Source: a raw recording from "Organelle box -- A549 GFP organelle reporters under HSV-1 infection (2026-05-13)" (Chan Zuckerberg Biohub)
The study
Live human A549 lung adenocarcinoma cells, each well carrying one of eight GFP organelle markers, are left uninfected or given mCherry-tagged herpes simplex virus 1 (HSV-1) at MOI 3 and imaged by spinning-disk confocal.

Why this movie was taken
It is one of 16 fields of infected well C5 with the RAB11A marker; uninfected well D5 (9 fields) is the control. The collection records organelles, cell shape, nuclei and viral signal together over infection. Fields may overlap and are not independent replicates; this one was not chosen for what it shows. Top left: GFP-RAB11A (recycling endosomes), a maximum projection that may not span the cells' whole depth. Top right: label-free phase reconstructed from brightfield, one plane. Bottom left: viral mCherry, which fills infected cells, one plane. Bottom right: Hoechst (DNA), one plane. Eight frames, at 0, 3, 6, 9, 12, 15, 18 and 21 h after virus addition; 0.352 µm per pixel. Contrast is fixed, gamma 0.7; the brightest parts can saturate. Bleaching, drift and focus are uncorrected. Cells can move, divide or detach unseen between frames.

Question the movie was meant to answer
Over 21 h after virus addition, do the RAB11A signal, cell shape, nuclei and viral mCherry change, and if so when and in which cells?

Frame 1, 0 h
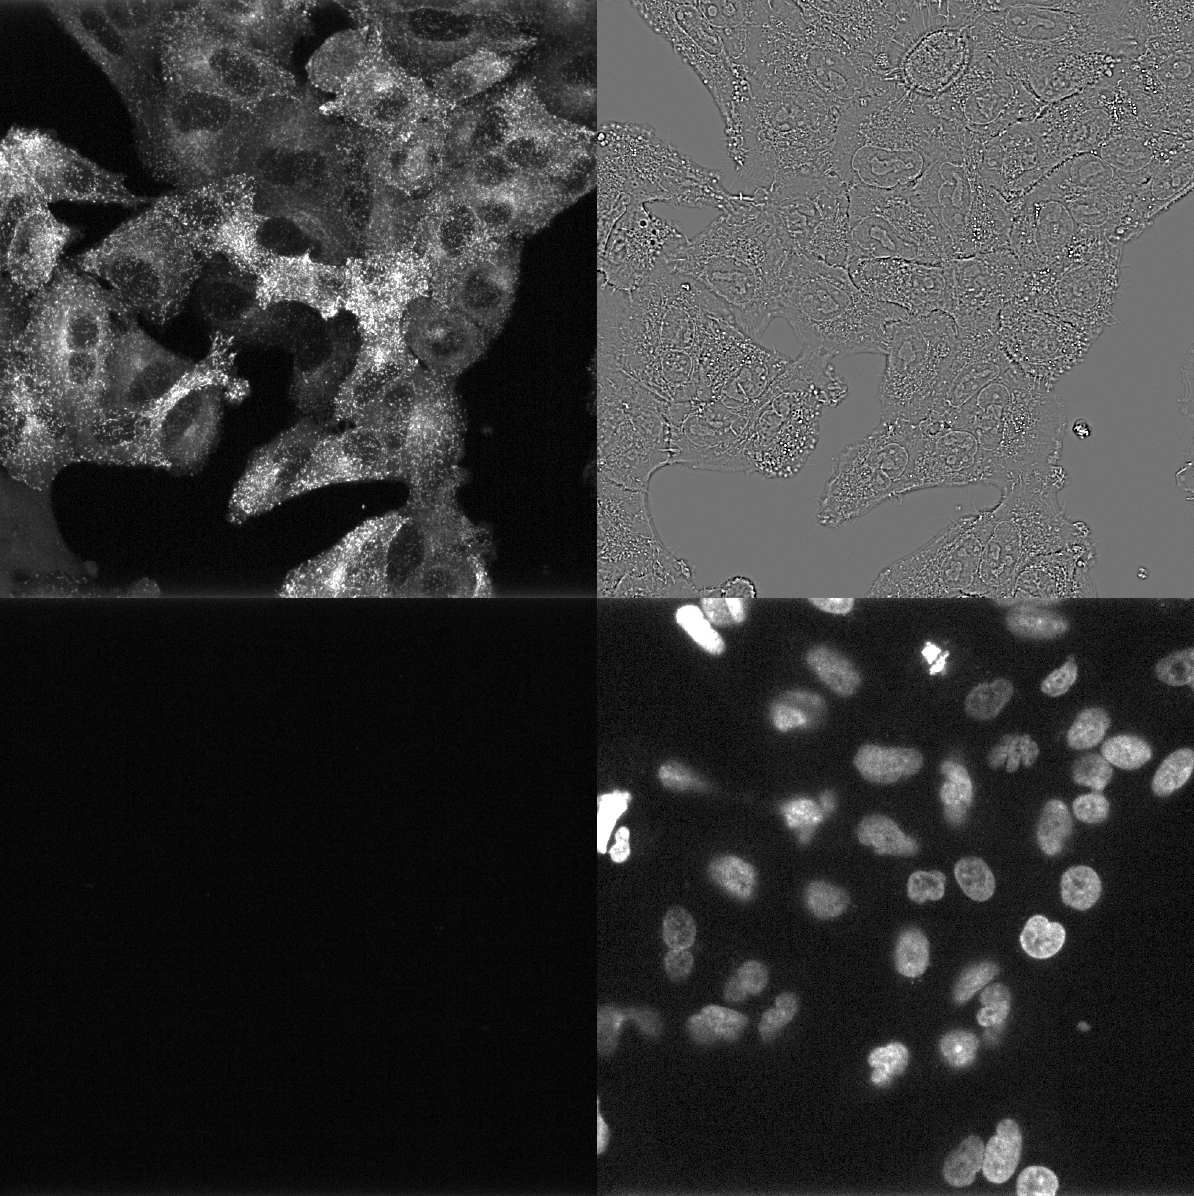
These A549 cells, an epithelial line from a lung adenocarcinoma, are growing as flat, joined islands with open gaps between them. In each cell RAB11A, a small GTPase, marks recycling endosomes, which return internalised receptors and membrane to the surface, usually from a pericentrosomal hub along microtubules. HSV-1 delivers its DNA into the nucleus, where it is transcribed and replicated and capsids assemble; these later acquire their final envelope from cytoplasmic membranes. RAB11 has been implicated in that late trafficking in some studies, so the experiment asks whether this compartment changes as infection proceeds, and in which cells.

At 0 h no cell shows mCherry above background, as expected before viral genes have had time to be expressed; this cannot show which cells have already taken up virus. GFP-RAB11A lies in fine puncta throughout the cytoplasm, clustered beside the nucleus in some cells and absent from most nuclei. Its level differs widely between neighbours, so later changes must be judged cell by cell. Cells are mostly well spread, with clear nucleoli. One rounded cell with compact, bright DNA and thin fibres to its surroundings is probably in mitosis. Some nuclei are already lobed, and a few at the left edge are very Hoechst-bright, so neither feature alone will indicate infection.

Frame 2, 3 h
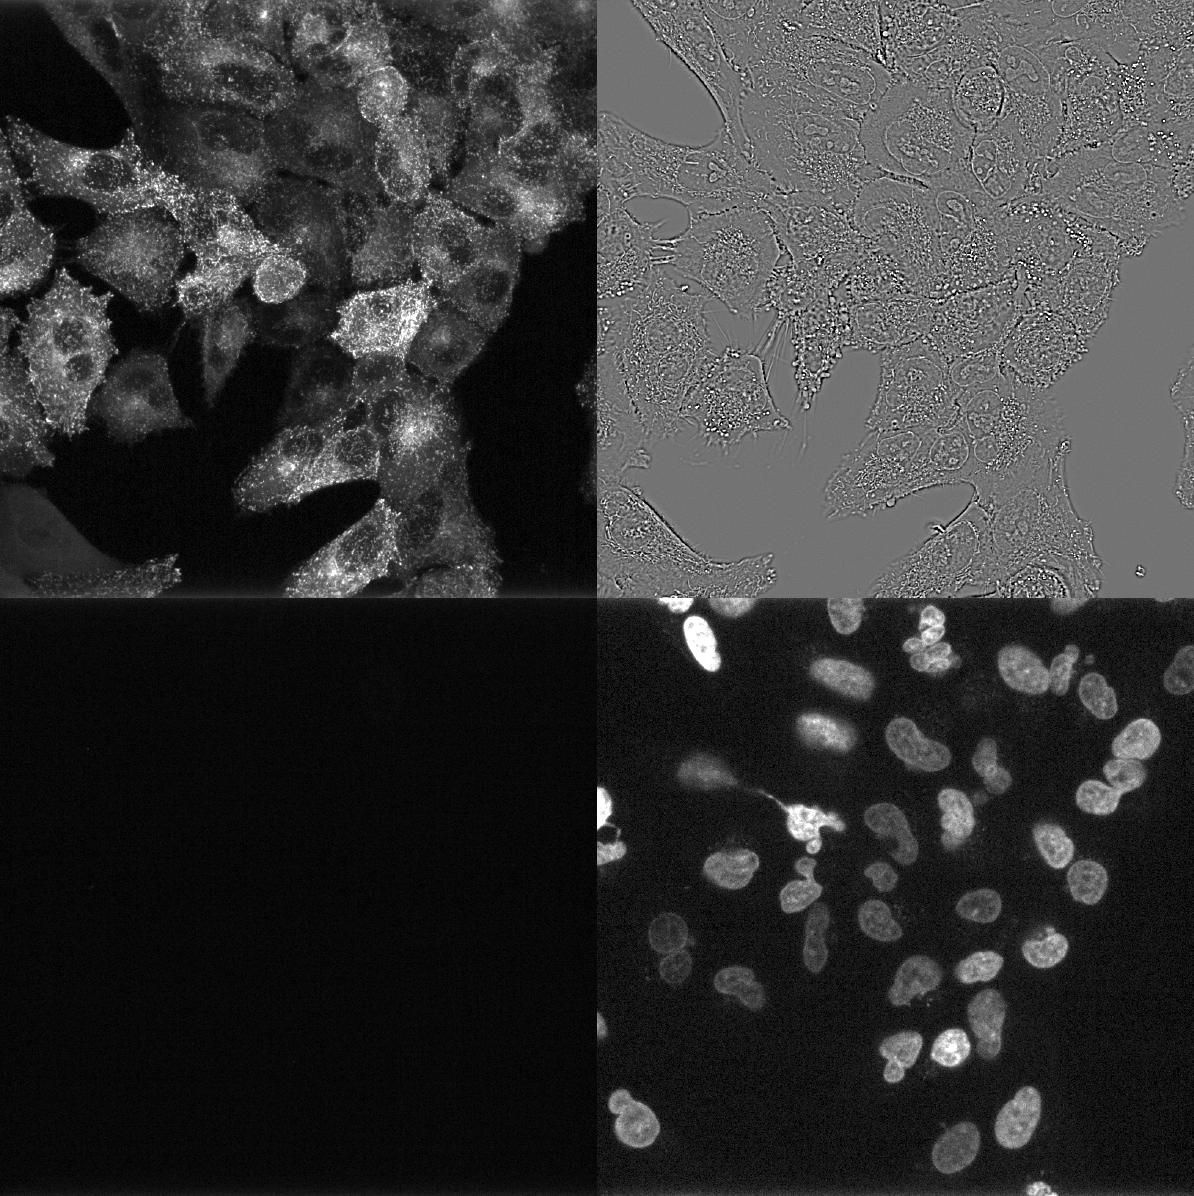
At 3 h infection is at most just becoming visible: one rounded cell near the top of the island is barely above the mCherry background, and no other cell is clearly positive. HSV-1 usually begins immediate-early and early transcription within this time, so virus may already be active in other nuclei without enough mCherry to detect.

Most of what changed looks like ordinary A549 behaviour. The islands rearranged as cells crawled: some at the central gap drew apart, trailing retraction fibres, while a cell at the lower left extended into open space. GFP-RAB11A remains punctate, with compact or radiating juxtanuclear hubs in several cells, as expected of recycling endosomes gathered near the centrosome. Brightness still differs between neighbours, with no shared rearrangement.

The rounded, probably mitotic cell is gone; its area now holds a cluster of decondensed nuclear lobes, suggesting faulty segregation, though its fate was not followed. A Hoechst-positive thread joins two nuclei, probably a chromatin bridge; a faint tail was already present at 0 h, so it need not be viral. Sharper focus makes nuclear lobes easier to see.

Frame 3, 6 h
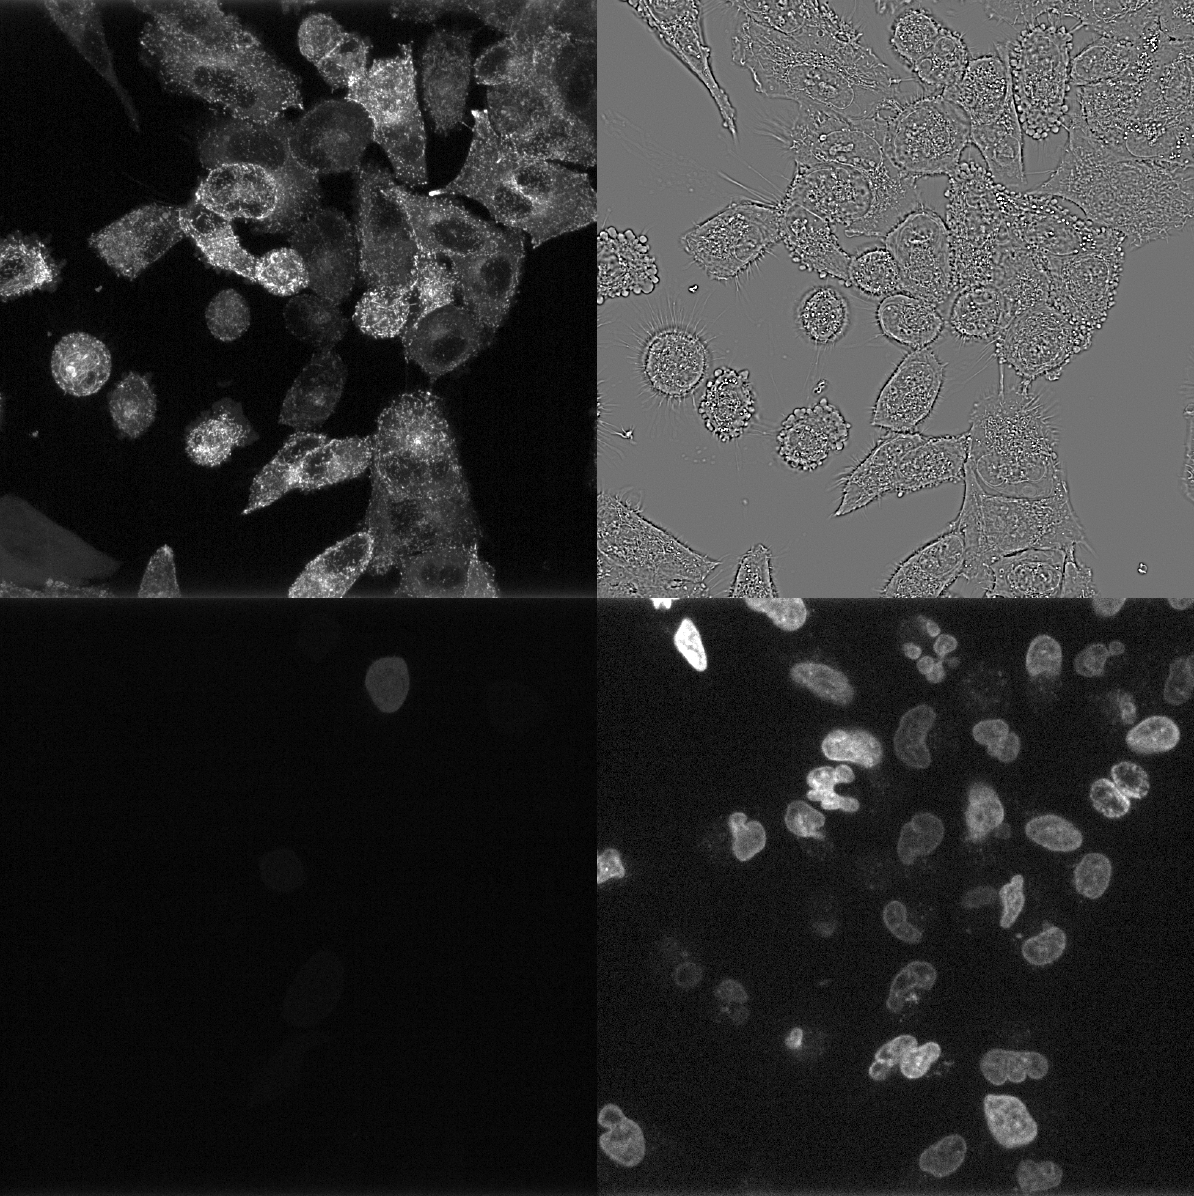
The infection is now visible, and many cells are losing their grip on the substrate. One rounded cell near the top of the island shows clear mCherry, and a few others, including some in the thinned central strip, are only just above background. Viral expression is therefore starting cell by cell rather than in step.

Cells along the left and centre have pulled in from spread shapes to compact or round ones; one is ringed by retraction fibres, and several are blebbing. Cell cover has fallen from about three quarters to three fifths of the field since 3 h, while cells in the uninfected well stayed spread and gained cover, so imaging stress alone is an unlikely cause. Rounding is a known early HSV-1 cytopathic effect, but most of these cells lack detectable mCherry: their adhesion and cortex may fail before the reporter appears, or something else in the inoculum may act. Apoptosis remains possible for one blebbing cell with small, compact DNA. Mitosis is unlikely for most, since condensed chromosomes are not evident. The right and lower islands stay flatter.

GFP-RAB11A remains punctate, crowded in contracted cells, probably because the same endosomes occupy less area. Two adjacent nuclei, apparently in one flat cell, have become mottled, which could be early chromatin remodelling by virus or ordinary cell-cycle change.

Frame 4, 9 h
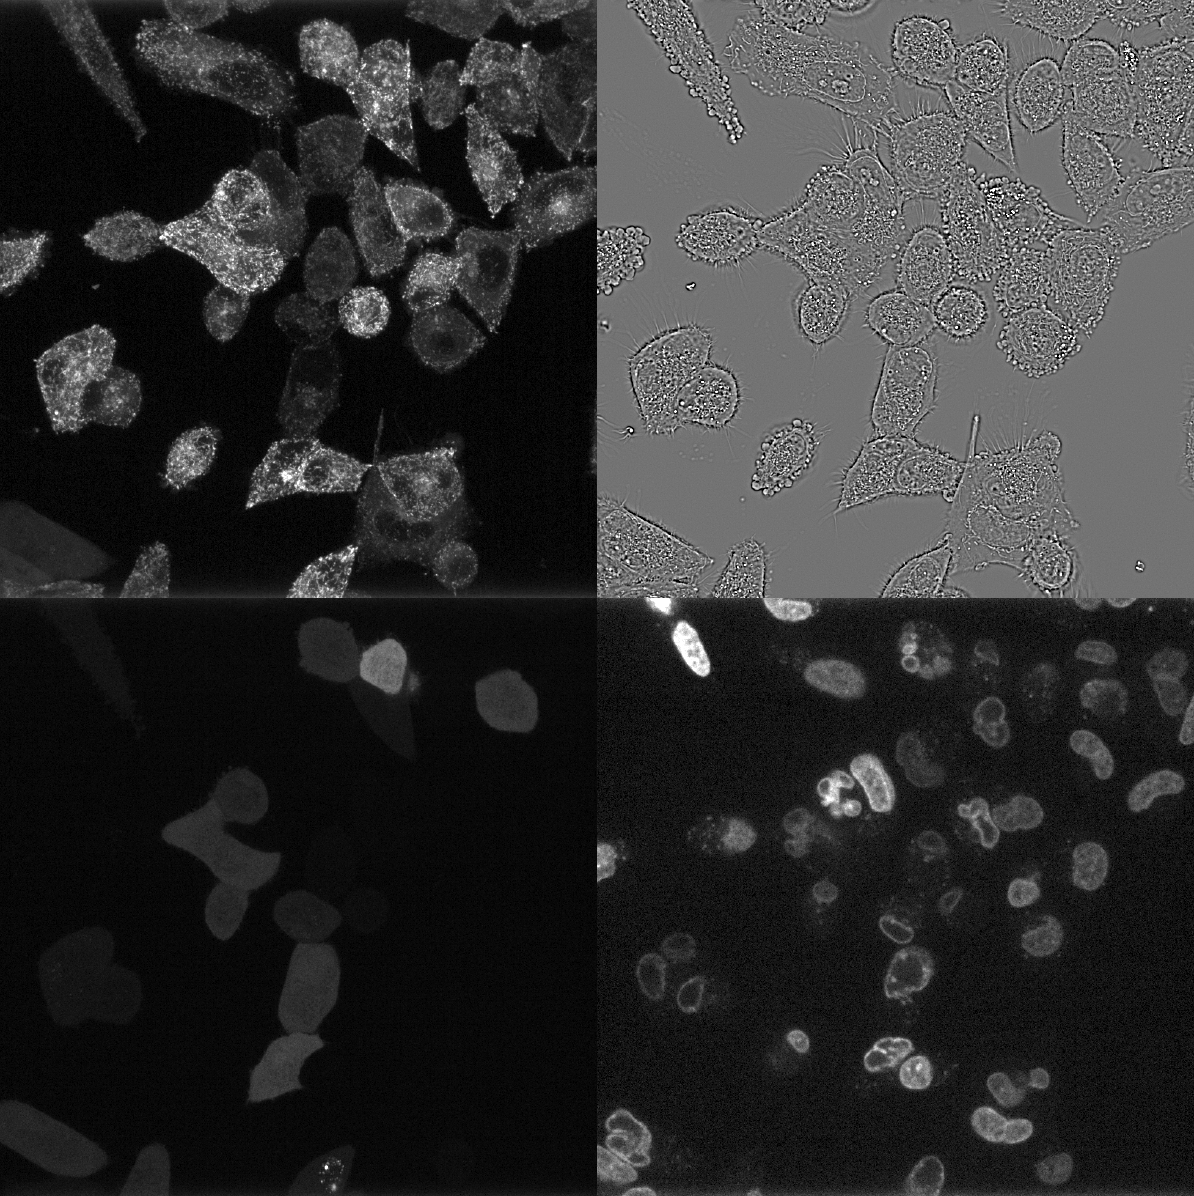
Viral gene expression is now widespread: more than a dozen cells carry mCherry, including the central-strip cells that were barely detectable at 6 h, while most of the right island remains negative. In several positive cells, including the central strip and lower-left edge, Hoechst has changed from filling the nucleus to outlining its rim. This fits HSV-1 replication compartments enlarging and pushing host chromatin outward, though those compartments are not labelled. The dim left-hand pair also has rimmed nuclei, so nuclear remodelling can accompany very weak mCherry.

Rounding and mCherry remain poorly matched. The right island has contracted and split despite little mCherry, whereas the left-hand pair appears to have re-spread from rounded, blebbing cells. The rounding at 6 h was therefore at least partly reversible and not necessarily death.

GFP-RAB11A stays punctate: one positive central cell has puncta throughout its cytoplasm, while its positive neighbour below keeps a compact juxtanuclear cluster. Infection has not yet produced one common rearrangement of recycling endosomes.

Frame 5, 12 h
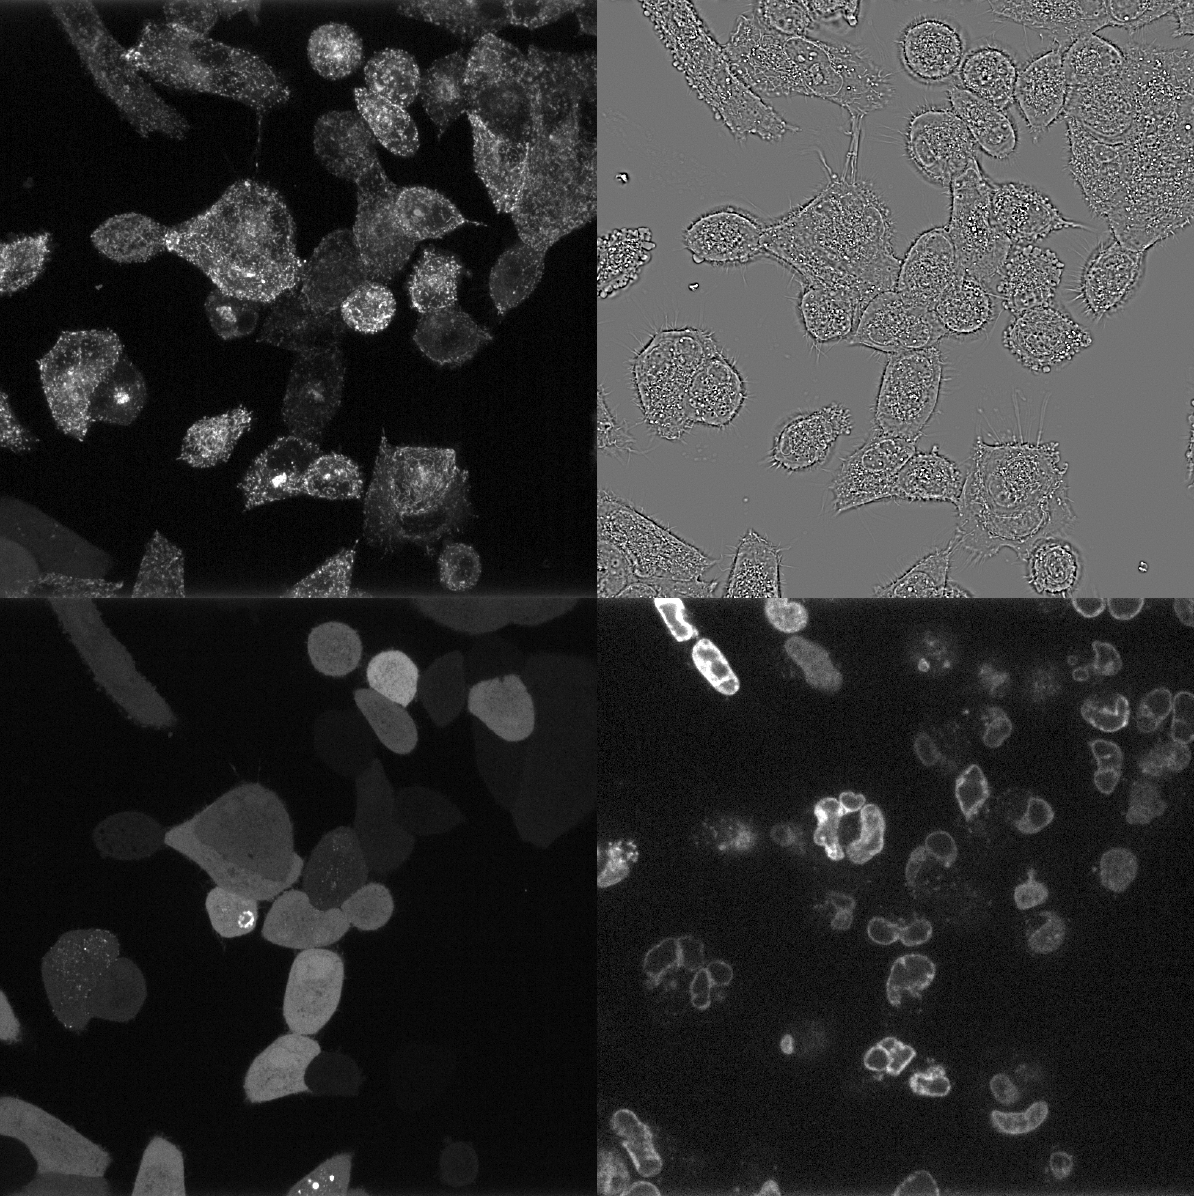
Infection now involves most of the field, and infected neighbours are probably fusing. At 9 h the right island was separate, contracted cells with little mCherry; a broad sheet there now holds at least five nuclei in one faint, even mCherry field about 50 µm long, with no internal borders. In the centre, a rounded positive cell and its mCherry-negative neighbour have become one body: the nuclei of both lie together in even mCherry, while a sharp step still separates it from the elongated cell below. Viral glycoproteins on infected cells can fuse membranes, although syncytia are typical of HSV-1 mutants rather than untreated wild type (PMC5962101); overlap with catch-up expression is less likely. Sharp steps around single cells beside the sheet show that fusion is selective.

Nuclear remodelling has spread: in the elongated upper-left cell, as mCherry rose, chromatin went from filling the nucleus to outlining dark interiors within 3 h, consistent with expanding viral replication compartments.

GFP-RAB11A has gathered into compact clusters in a subset of cells, including the smaller left-hand partner and two lower neighbours, one with only dim mCherry. This may reflect endosomes drawn to the microtubule-organising centre or stalled recycling; other positive cells keep dispersed puncta. One clustered cell also has a mCherry-bright ring near its RAB11A patch, of unknown identity.

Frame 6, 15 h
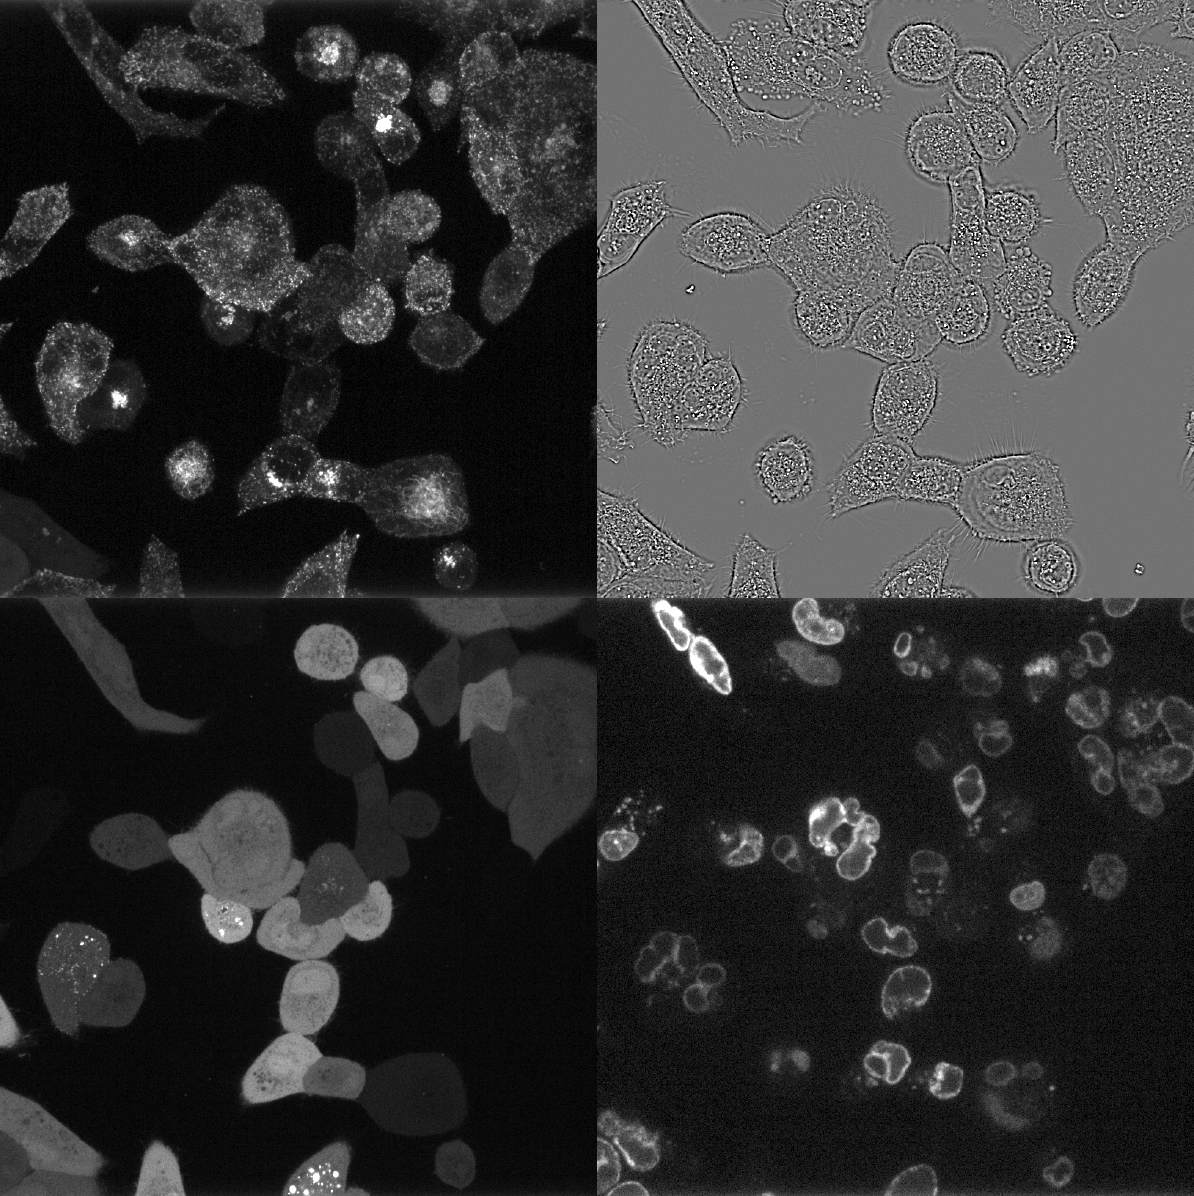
Recycling endosomes are now gathering beside the nucleus in many more infected cells. In the upper rounded cell and the elongated one just below it, both mCherry-positive at 12 h, GFP-RAB11A has condensed from scattered puncta into central clusters; nothing so dense appears in the uninfected well. At the lower right, two overlapping cells with very different RAB11A levels at 12 h now share one rounded outline with even, newly clear mCherry, so they have probably fused; their RAB11A forms a dense mass with radiating threads, probably endosomes or tubules along microtubules.

Because fixed-shape neighbours cluster too, contraction alone is unlikely to explain this; inward transport or blocked outward recycling could. It is not universal: the large multinucleate central body has strong mCherry but dispersed puncta. The spread upper-left cell, nearly mCherry-negative, keeps scattered puncta and an evenly filled nucleus.

Small mCherry-excluding spaces, probably vacuoles, are now clear in the upper rounded cell and one lower cell; the cell left of the central body already had a few at 12 h. mCherry has also risen across the right sheet. The ring noted at 12 h has given way to several bright spots, and spots have increased in two other cells; they could be protein aggregates or vesicles.

